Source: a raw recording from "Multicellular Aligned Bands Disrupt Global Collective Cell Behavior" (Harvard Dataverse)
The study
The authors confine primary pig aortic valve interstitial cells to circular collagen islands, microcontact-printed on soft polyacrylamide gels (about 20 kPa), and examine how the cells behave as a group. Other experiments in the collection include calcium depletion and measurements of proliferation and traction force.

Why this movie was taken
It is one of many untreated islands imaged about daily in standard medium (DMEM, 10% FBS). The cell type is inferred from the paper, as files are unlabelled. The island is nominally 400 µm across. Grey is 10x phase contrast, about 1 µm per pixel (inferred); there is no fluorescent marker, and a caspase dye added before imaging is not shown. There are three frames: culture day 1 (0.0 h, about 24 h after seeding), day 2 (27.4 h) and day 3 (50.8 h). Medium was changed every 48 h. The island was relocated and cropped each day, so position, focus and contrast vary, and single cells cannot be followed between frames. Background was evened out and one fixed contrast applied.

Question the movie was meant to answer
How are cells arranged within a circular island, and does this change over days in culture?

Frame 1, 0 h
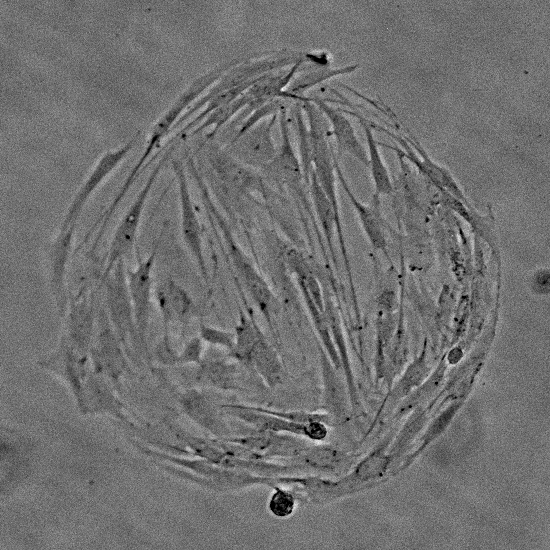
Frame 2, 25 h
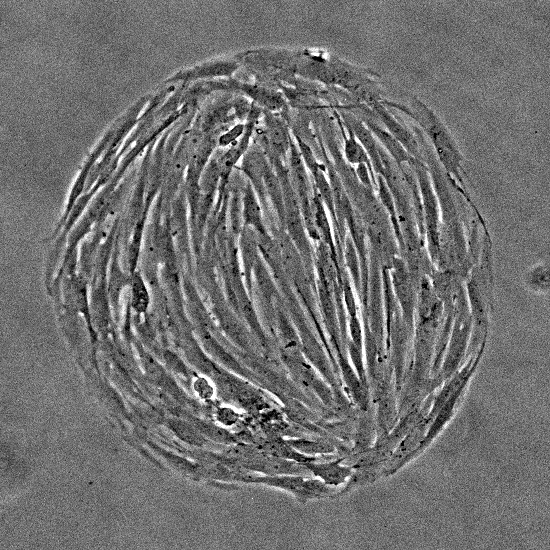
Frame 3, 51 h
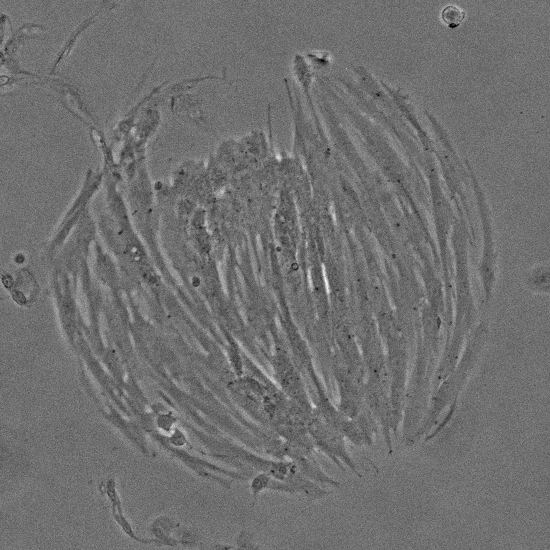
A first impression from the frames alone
A local lesion is already present on day 2 where the sheet opens on day 3. Seen: on day 2 the packed spindles near the upper defect are interrupted by a dark, granular, bright-edged cell in a small disordered pocket. Neighbouring spindles arch over or hook around it. On day 3 the bare notch opens at or next to this place. The notes link the notch to the defect but not to this earlier lesion. Inference: a dying, rounding or extruding cell at the defect could have seeded the tear, which gives a more specific precursor than tension alone. One pocket in one island could be coincidence, because similar bright-edged or granular cells in the lower left on day 2 sit in tissue that stays covered.

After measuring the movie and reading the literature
A misfit cell sits where sheet later opens
In one small island of heart-valve cells, an odd cell lying across its neighbours on day 2 sits at the edge of a gap seen on day 3; similar odd cells and similarly disordered spots elsewhere open no gap, so whether the cell caused the gap is untested.

Cause and sequence cannot be tested here: there is no death marker, no force map and no frame between days 2 and 3. The location claim holds in one island; the claim that a lesion seeded the tear does not gain specific support.

On day 2 a dark rod-shaped cell with a bright outline lies across the spindles inside the upper rim, and neighbours arch around it. Fixed marks stay within about 4 px. The cell falls on the inner edge of the day-3 notch, 3-4 px inside a hand outline or 8 px outside a stricter mask; the lower half of the pocket stays covered. So the stated refutation is not met. Yet a random point would be inside or within 5 px about 7% of the time, and only 1 of the 7 best similar bodies touches the notch. The lower-left pocket, rounded and truly granular, stays covered. Islands 4-1 and 6-2 carry similar bodies and show no bare patch inside the rim on day 4.

Architecture offers another locator. Interior cells point along 106 degrees and the notch lies at 100-106 degrees, with a smaller loss near the opposite pole. The deepest order minimum is 21-23 px inside the notch at three smoothing scales, and disorder was already at the site on day 1. In island 27-1 the two large losses also hold day-2 order minima, one of them at two of three scales.

A test across islands weakens this account too. Equally deep minima near the rim in 4-1 and 6-2 did not open, and hand-picked crossing cells also lie in both 27-1 losses. Neither an odd cell nor a disordered spot is sufficient, and one is not shown to predict better than the other. I still favour opening at a disordered band end with the odd cell as companion (about 55%), because disorder came first and the lost tissue is mainly between the cell and the rim; local adhesion or handling, seeding by the cell, and coincidence remain at about 14-15% each.

The source paper could not be opened; from memory, unverified, its abstract reports detachment at band endpoints. The nearest opened work models holes nucleating at orientation defects and extrusion near defects. What remains possibly new is a single visible odd cell marking a later rim opening, on the evidence of one island and a loose repeat. Background division and daily cropping can sharpen the cell's edge but cannot make the notch. Caspase images, blinded scoring and 10-30 min imaging would decide it.

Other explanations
1. A dying or extruding cell seeded the tear: about 14%. For: on the notch edge; hand-picked crossing cells at both 27-1 losses. Against: no death marker; rod-shaped, not rounded or fragmented; 6 of the 7 best bodies here, and those in 4-1 and 6-2, open nothing; disorder at the site precedes it.
2. Coincidence: about 14%. For: 7-8.5% per point with many candidates. Against: low local order at the cell, loose repeat in 27-1.
3. Weak printing or adhesion, or handling (medium change, relocation): about 15%. For: stray cells on day 3, medium changed every 48 h; defects alone do not predict opening. Against: site covered on day 2; losses roughly along the alignment axis in 2 of 2 opening islands.
4. Imaging artefact: under 2%. Frames are daily relocated crops, background-divided with one contrast; this can sharpen bright edges on day 2 but cannot create a notch about 100 px wide, and registration holds to about 4 px. No projection or averaging is involved. The daily excerpt does hide the order of events.

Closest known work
Nearest opened: PMC13469578, a phase-field model where topological defects concentrate strain and nucleate holes; it describes Sonam et al. 2023 (PMC7614076, not openable), where holes in MDCK sheets on soft gels correlate with defects. Same: opening at an orientation defect, soft gel. Differs: epithelium or simulation, interior holes, no rim.
PMC10112887 (opened): simulated cell extrusion correlates with half-integer defects through localized stress. Same: a displaced cell near a defect. Differs: no tearing.
PMC5439518 (Saw et al. 2017, not openable; described): extrusions correlate with +1/2 defects in epithelia.
PMC10334361 (source, NOT opened; memory only): detachment at band endpoints in these islands.
Left as new: only the possibility that one visible odd cell marks the later edge of a rim opening in a valve-cell island, seen once here and loosely in 27-1.

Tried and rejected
Coverage segmentation bridged the notch; replaced by a bare mask and hand outline. The first body detector missed the pocket cell; the relaxed one finds it but also picks up gaps and spindles, so counts between islands are rough, and (426,329) in 27-1 was found by eye only. The all-movie bare scan took its threshold from corners that contain stray cells or a black margin in some frames: it flags most of 24-2 frame 3 (121,170 px) and 16,786 px in 6-2 frame 3, so both values are discarded; a check stands for 24-2. It detects the 27-1 day-4 losses (2,390 and 5,237 px) and gives 0 px for 4-1 and 6-2 on day 4; 6-2 day 3 looks covered by eye. Order minima also occur in sparse areas on days 1-2, so they are not all true defects. No statistic across islands was attempted with two openings.

